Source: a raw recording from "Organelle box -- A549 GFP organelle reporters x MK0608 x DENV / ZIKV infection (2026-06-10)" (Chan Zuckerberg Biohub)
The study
Live A549 human lung adenocarcinoma cells carrying a GFP organelle marker and an mCherry virus reporter were filmed with or without dengue or Zika virus, and with MK-0608, an inhibitor of viral genome replication, or its solvent DMSO.

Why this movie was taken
It is one of 16 fields of the Zika plus DMSO (no drug) condition, to set beside Zika plus MK-0608 and uninfected wells. Top left: GFP-SEC61B, marking endoplasmic reticulum (ER). Top right: label-free phase, one plane. Bottom left: mCherry pAL17, a ZIKV translocation sensor; from general knowledge, such sensors are anchored in the ER and enter the nucleus once cut by the viral protease. Bottom right: merge, GFP green, mCherry magenta. Spinning-disk confocal, 0.352 µm per pixel. Four frames, at 0, 6, 12 and 18 h after the first; filming began a few hours after virus was added, exact delay and dose not given. GFP is a maximum projection that may not span the whole cell depth. Gamma 0.7, fixed contrast; brightest parts can saturate. No correction for bleaching, drift or focus. Cells can move, divide or detach unseen between frames.

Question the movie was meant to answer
In Zika-exposed cells without drug, do the distributions of the ER marker and the virus sensor, and the look of the cells, change over 18 h, and if so when and in which cells?

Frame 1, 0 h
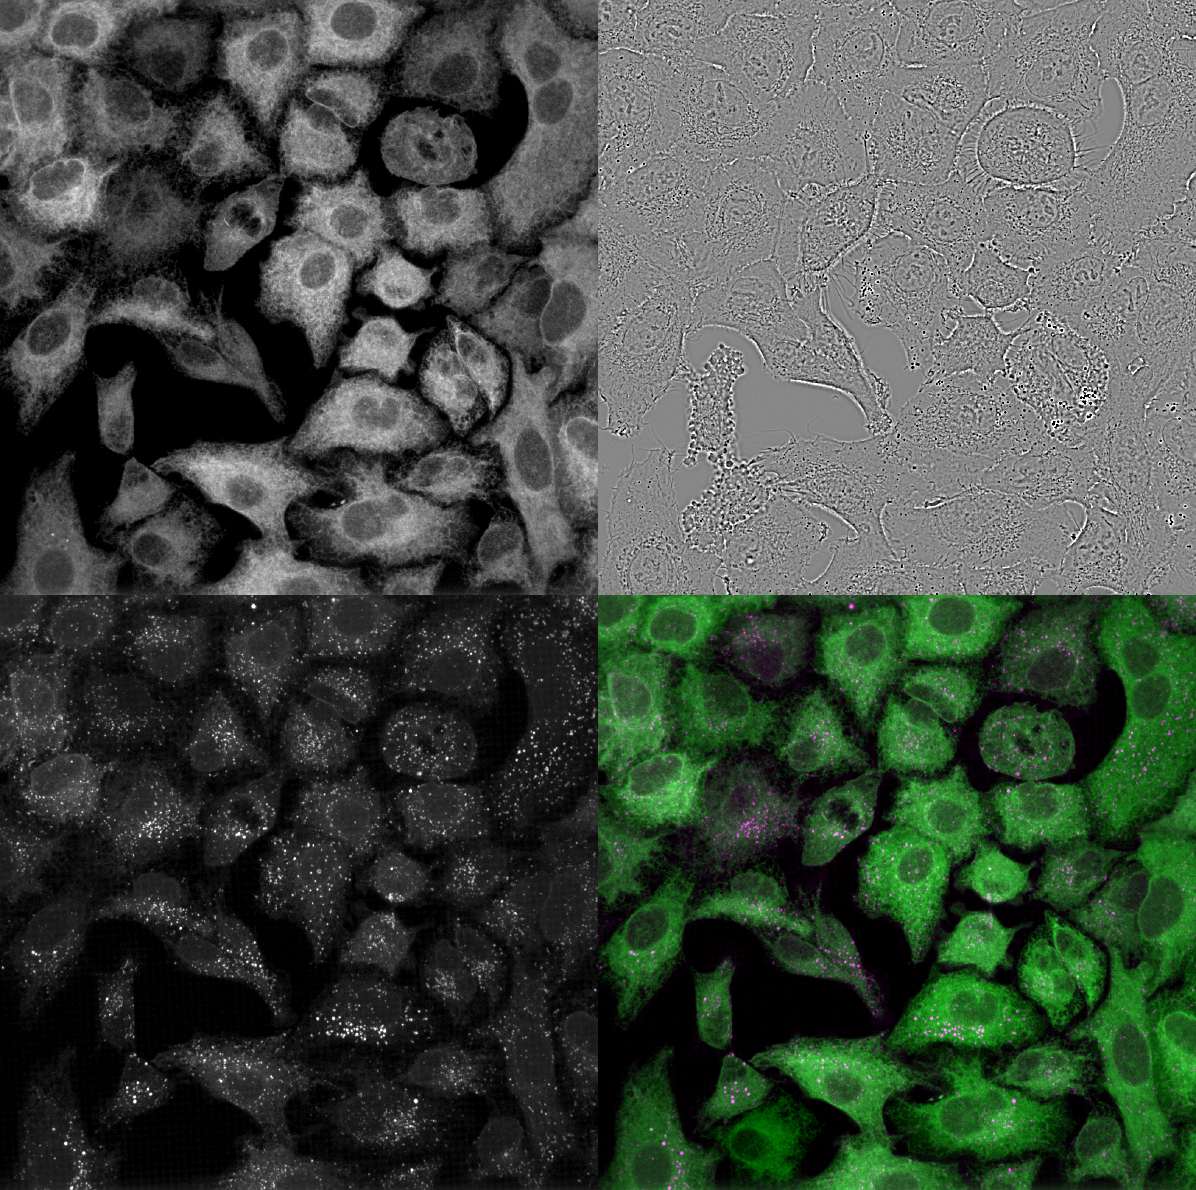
Zika virus builds its factory in the very organelle labelled here. In other work, its RNA is translated at the ER into a polyprotein that host proteases and viral NS2B-NS3 cut apart, while the genome is copied in pockets of remodelled ER membrane, often gathered beside the nucleus. SEC61B, part of the translocon that feeds new proteins into the ER, shows that membrane's layout. The sensor should stay at the ER until the viral protease cuts it, then release mCherry into the nucleus. Without drug, replication can proceed, so the movie asks which cells reach those stages and when.

At this point most cells keep an ordinary ER: SEC61B is dense around a dark nucleus, traces the nuclear envelope, and thins into a lacy peripheral network. The sensor is a faint haze plus cytoplasmic puncta, possibly lysosomes or aggregates, and no nucleus is clearly filled, so protease activity is not yet evident; early infection remains possible. The culture is still cycling: a rounded cell held by retraction fibres, and another whose ER is excluded from a central spindle-like zone, are probably in mitosis. A few narrow cells beside the gap have heavily beaded, bleb-like margins, suggesting stress, though infection cannot be assumed as its cause.

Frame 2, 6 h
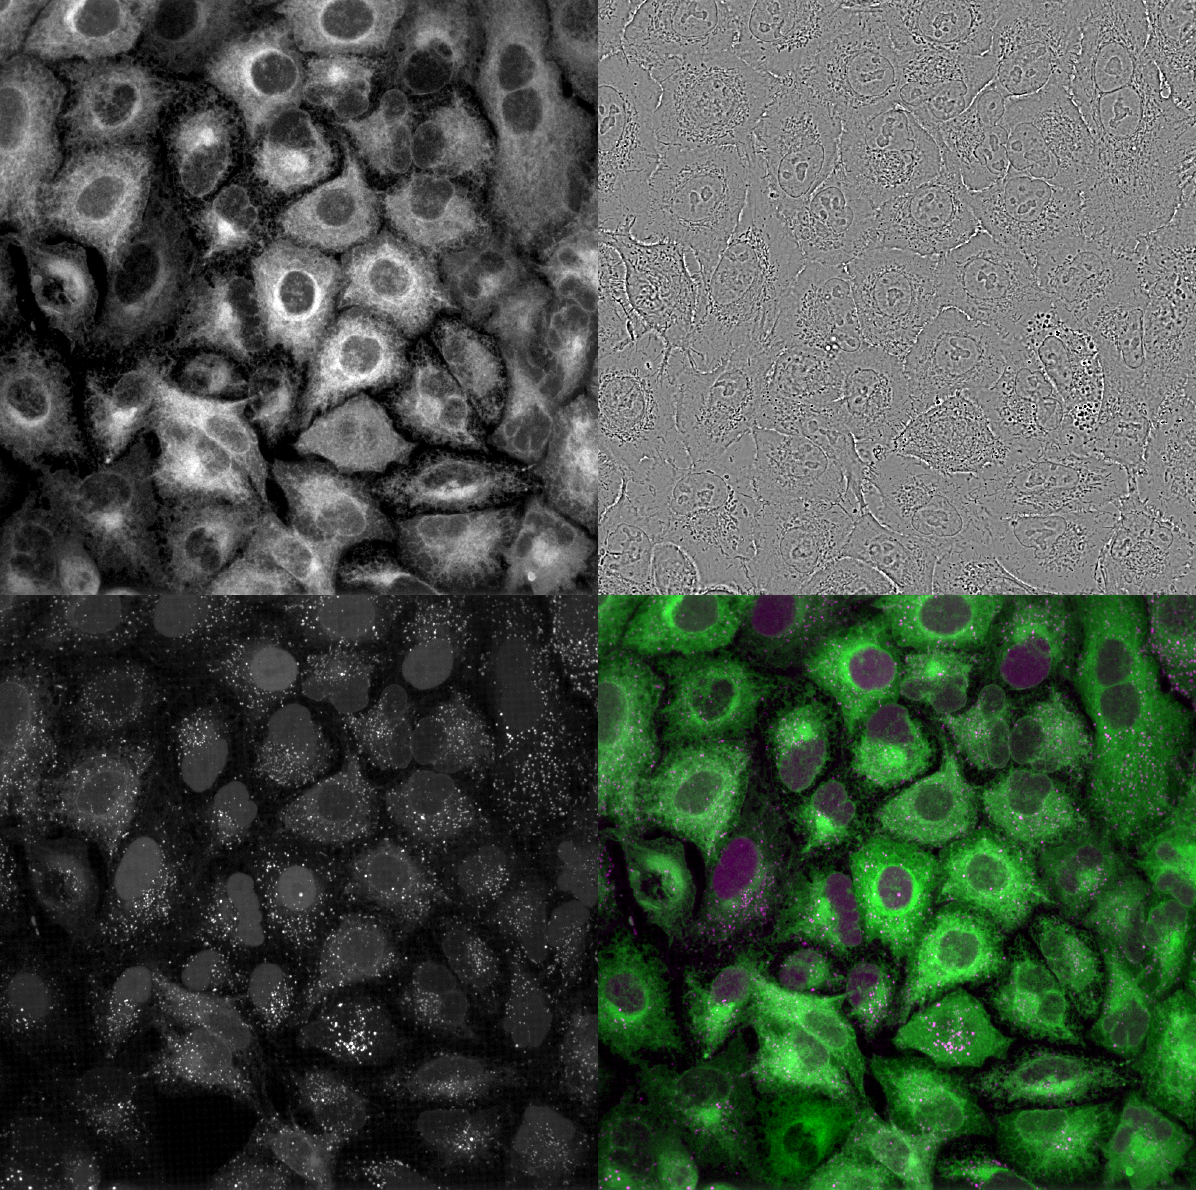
Zika has probably moved from entry to active polyprotein processing in some cells. Sensor mCherry now stands out in about 15 nuclei, most still faintly filled, as expected if NS2B-NS3 has begun to cut its ER anchor. The ER has reorganised too: in many cells SEC61B is concentrated in a dense patch beside the nucleus or a thick ring around it, and several nuclei are indented or lobed next to the patch. In other work, Zika gathers ER into perinuclear factories and leaves the rest of the network sparser (PMC10754076), though this marker cannot show the replication pockets, and a modest ring can also occur in uninfected cells.

Infection looks asynchronous. A dim-SEC61B cell has a strongly filled nucleus with only a faint ER focus beside it, while the large binucleate cell and a flat cell rich in puncta keep an even ER and unfilled nuclei.

The culture is still dividing. At least one cell has rounded up with an ER-free central zone, probably in mitosis. Where the large rounded cell stood at 0 h there are now two adjoining cells, probably its daughters, whose nuclei are lobed or in pieces. The gap has largely closed as cells spread or moved in, so there is no widespread cell loss yet.

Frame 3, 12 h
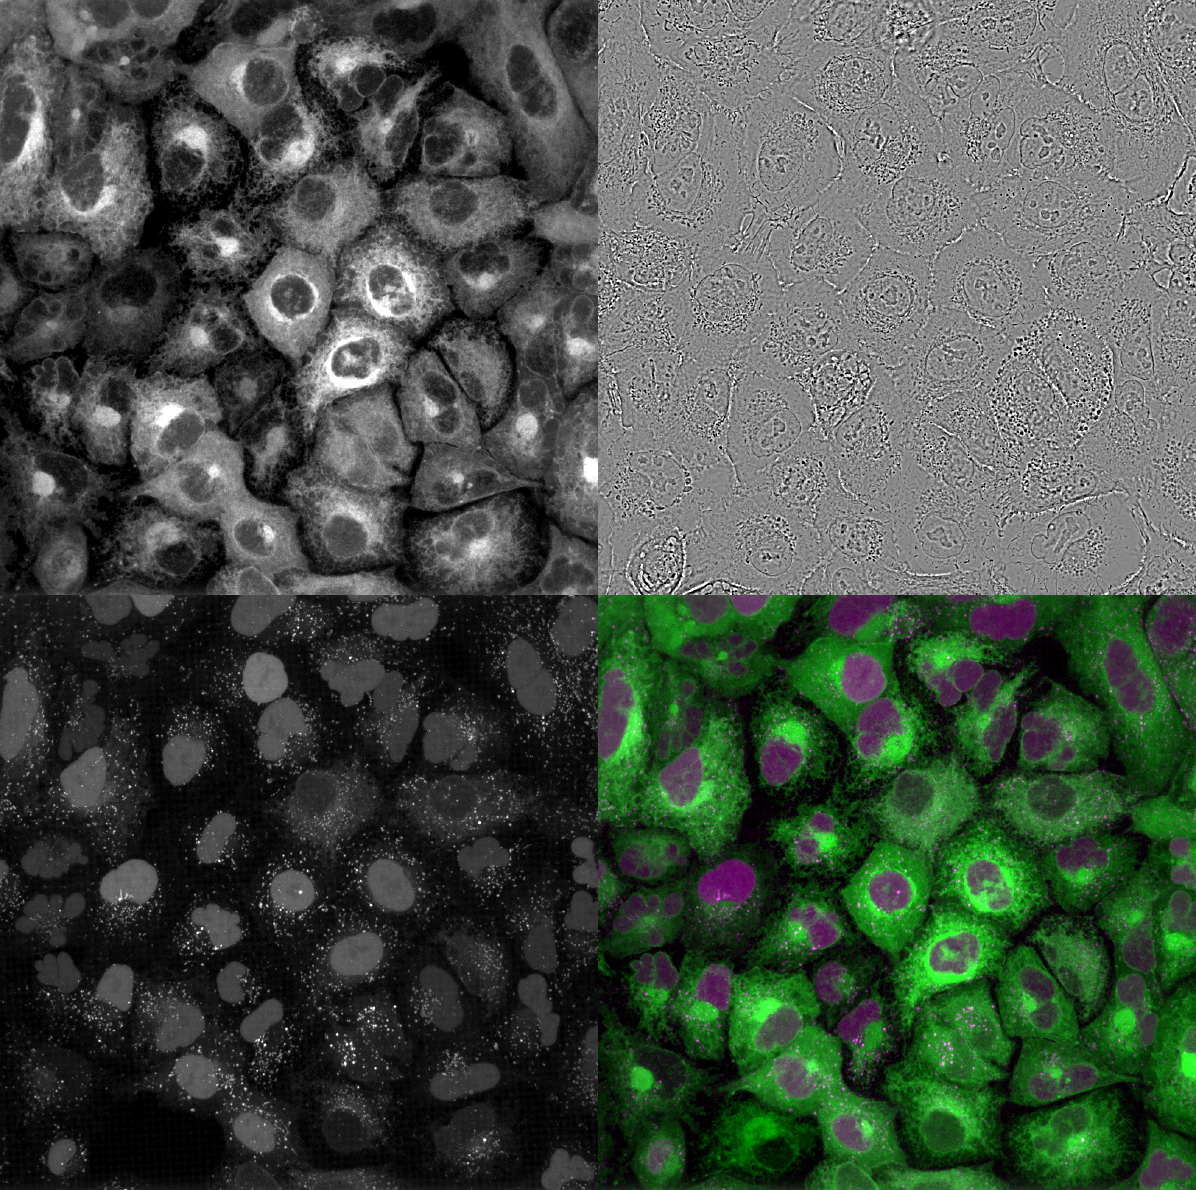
Viral protease activity has probably spread to more than half of this field, in the largest step so far: sensor-filled nuclei rise from about 15, mostly faint, to about 30, most of them bright, and these cells lose much of their cytoplasmic sensor haze. The ER of infected cells is collapsing inward. Patches that were diffuse at 6 h are now compact masses beside the nucleus, and the remaining ER in many of these cells is an open, sparse network. Some nuclei bend around the masses; in other Zika work too, the nucleus becomes bean-shaped beside the ER-derived factory (PMC8699624).

A second nuclear shape may come from division. A rounded, probably mitotic cell of 6 h has been replaced by two adjacent cells with petal-like nuclei, each gathered around a small ER focus. A similar pair lies near the field's edge. Probably the nuclei re-formed in lobes after mitosis in cells whose ER was already altered, although the division itself was not seen.

The sensor now fills the large binucleate cell's nuclei, so it was a late responder. Two neighbouring central cells had an ER ring before nuclear filling; now their nuclei are filled and the ring is brighter. In the dim-SEC61B cell, a filled nucleus and faint focus were already together at 6 h; the focus is now broader and the nucleus indented. Several cells with an even ER still have unfilled nuclei, linking the two changes.

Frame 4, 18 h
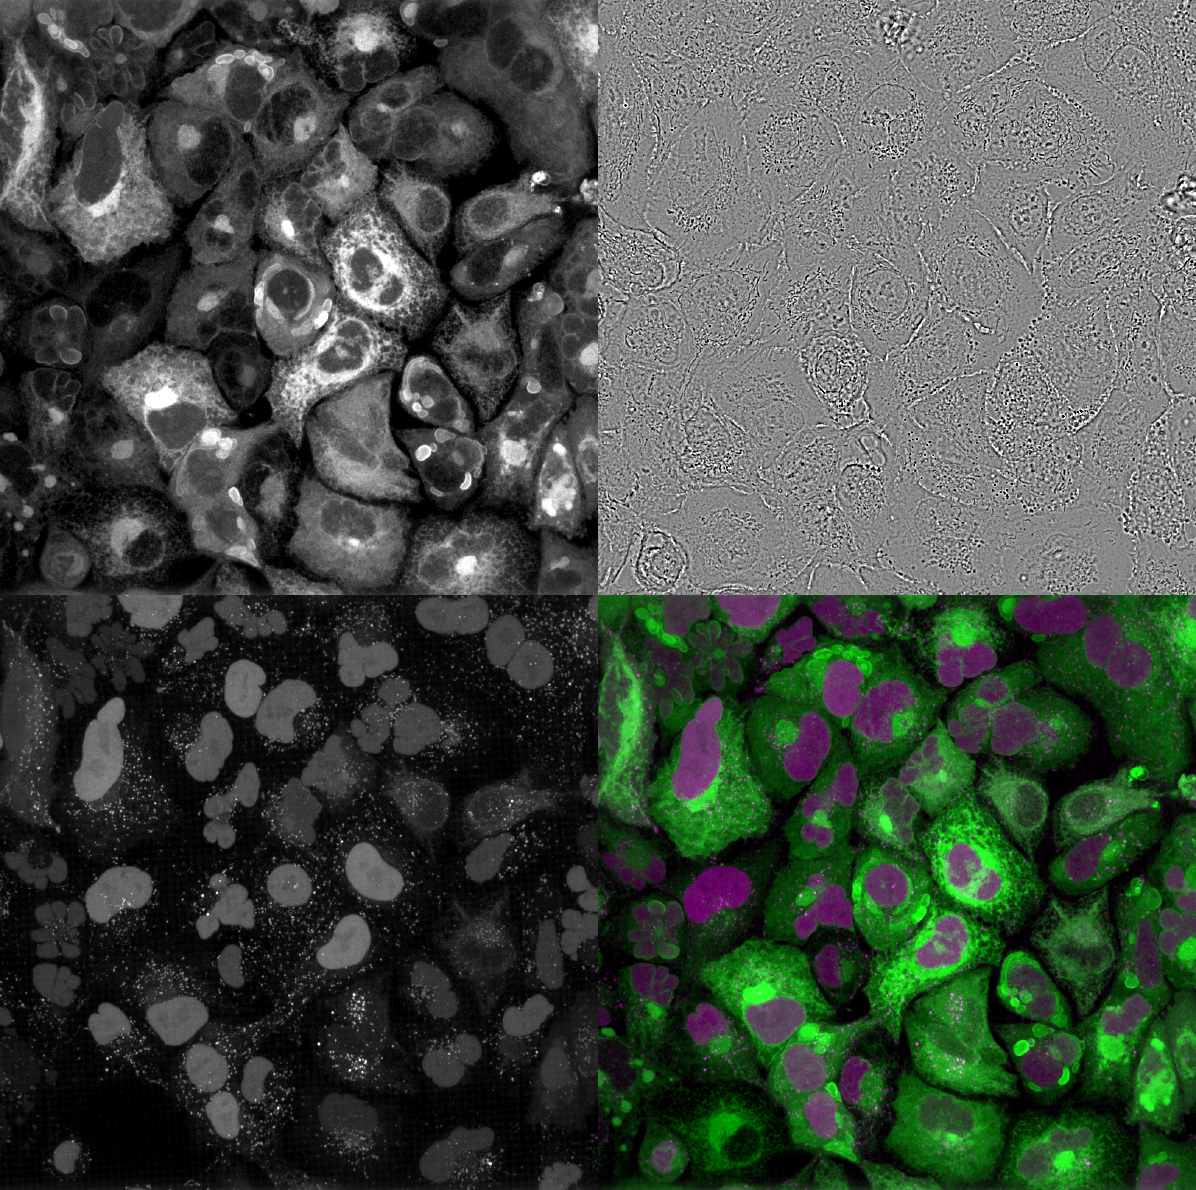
Infected cells now seem to be entering a later stage, in which the ER packs into discrete bodies as well as a single perinuclear mass. Several cells with sensor-filled nuclei have gained smooth, sharply edged SEC61B bodies, the larger ones about 3-6 µm long and some bright-rimmed, near the nucleus or cell edge, while the remaining ER has lost much of its lacy texture. In one central cell, curved slabs have replaced the continuous ring. These could be stacked or whorled membranes or swollen ER; abundant GFP-tagged ER protein might promote stacking. Some rimmed ovals are different: they contain sensor and belong to petal-like nuclei, so there SEC61B marks the nuclear envelope.

The two neighbouring bright-ring cells took another course: their ER became a coarse honeycomb around dark spaces. Phase shows no large vacuoles there, so displaced organelles or small dilated compartments are likelier than one big swelling.

The count of sensor-filled nuclei has levelled off at about 30, though a few cells still convert. A lower-central cell, whose ER was broadly dense beside a round, unfilled nucleus at 12 h, now probably has a compact focus, a lobed nucleus and modest nuclear sensor. The folded, puncta-rich cell still shows neither change, nor do a few other cells, among them two small neighbours with oval nuclei that may be daughters of one even-ER cell. Despite some rounded or blebbing material, most cells remain attached, so severe ER remodelling precedes any widespread detachment here.

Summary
Zika virus makes and cuts its polyprotein at the ER and, in other work, copies its genome in remodelled ER membrane. Here SEC61B reports the ER's layout, and nuclear mCherry reports likely viral cutting of the ER-anchored sensor. At 0 h most cells kept a lacy, evenly spread ER and unfilled nuclei. By 6 h about 15 nuclei had gained sensor, mostly faintly, and ER had gathered beside or around nuclei, some of them indented. By 12 h about 30 nuclei were filled, most brightly, including those of the large binucleate cell; ER patches had become compact masses and some nuclei were petal-like. By 18 h the filled count had levelled off, several infected cells held smooth, sharply bounded ER bodies, and two bright-ring cells had a coarse honeycomb ER. Cells entered this sequence at different times and took different routes. Most stayed attached, so the virus probably reorganises the ER well before it destroys this layer, although brief events and replaced cells could be missed.

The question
The movie answers the question largely, but not the order of events. Both distributions change: ER gathering is plain by 6 h, nuclear sensor rises most between 6 and 12 h, and ER structure becomes severe at 18 h. The dim-ER cell had a filled nucleus and a faint ER focus by 6 h; two central cells showed an ER ring at 6 h and filling by 12 h, though a ring alone can occur without virus; the binucleate cell filled by 12 h with little ER collapse; a lower-central cell changed modestly by 18 h; the folded, puncta-rich cell and a few others never clearly changed. Cell outlines changed much less. Three uninfected fields had almost no sensor-filled nuclei and no comparable spread of compact ER masses over 18 h, which supports infection as the cause. In one Zika plus MK-0608 field, filling was rare until 12 h and partial at 18 h, so the drug probably delays it; more wells are needed.

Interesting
1. A lower-left cell has SEC61B but almost no mCherry. Its nucleus stays dark, yet ER is gathered beside it by 6 h and remains so at 18 h. ER gathering probably does not need the sensor, and a dark nucleus need not mean no infection. Moderately sure; stain NS3 or double-stranded RNA in sensor-negative cells.

2. Petal-like nuclei at 12 h include a pair standing where one mitotic cell was at 6 h. Faulty nuclear re-formation after division may make them; in other cell lines Zika causes extra centriole foci and sometimes multipolar spindles (PMC5303270). ER pressing on the nucleus could add lobes, and milder lobing occurs without virus. Sure of the shape, moderately sure of the link. Image DNA and lamin every few minutes, and block division before infection.

3. Smooth ER bodies and honeycomb ER are prominent late, in different cells. They could be membrane stacks and dilated or displaced compartments, following infection stage or SEC61B level; GFP pairing as a cause of stacking is disputed (PMC2737311). Sure they appear, unsure of their nature. Use correlative electron microscopy, untagged cells, a monomeric GFP tag, and MK-0608 added after nuclear filling.

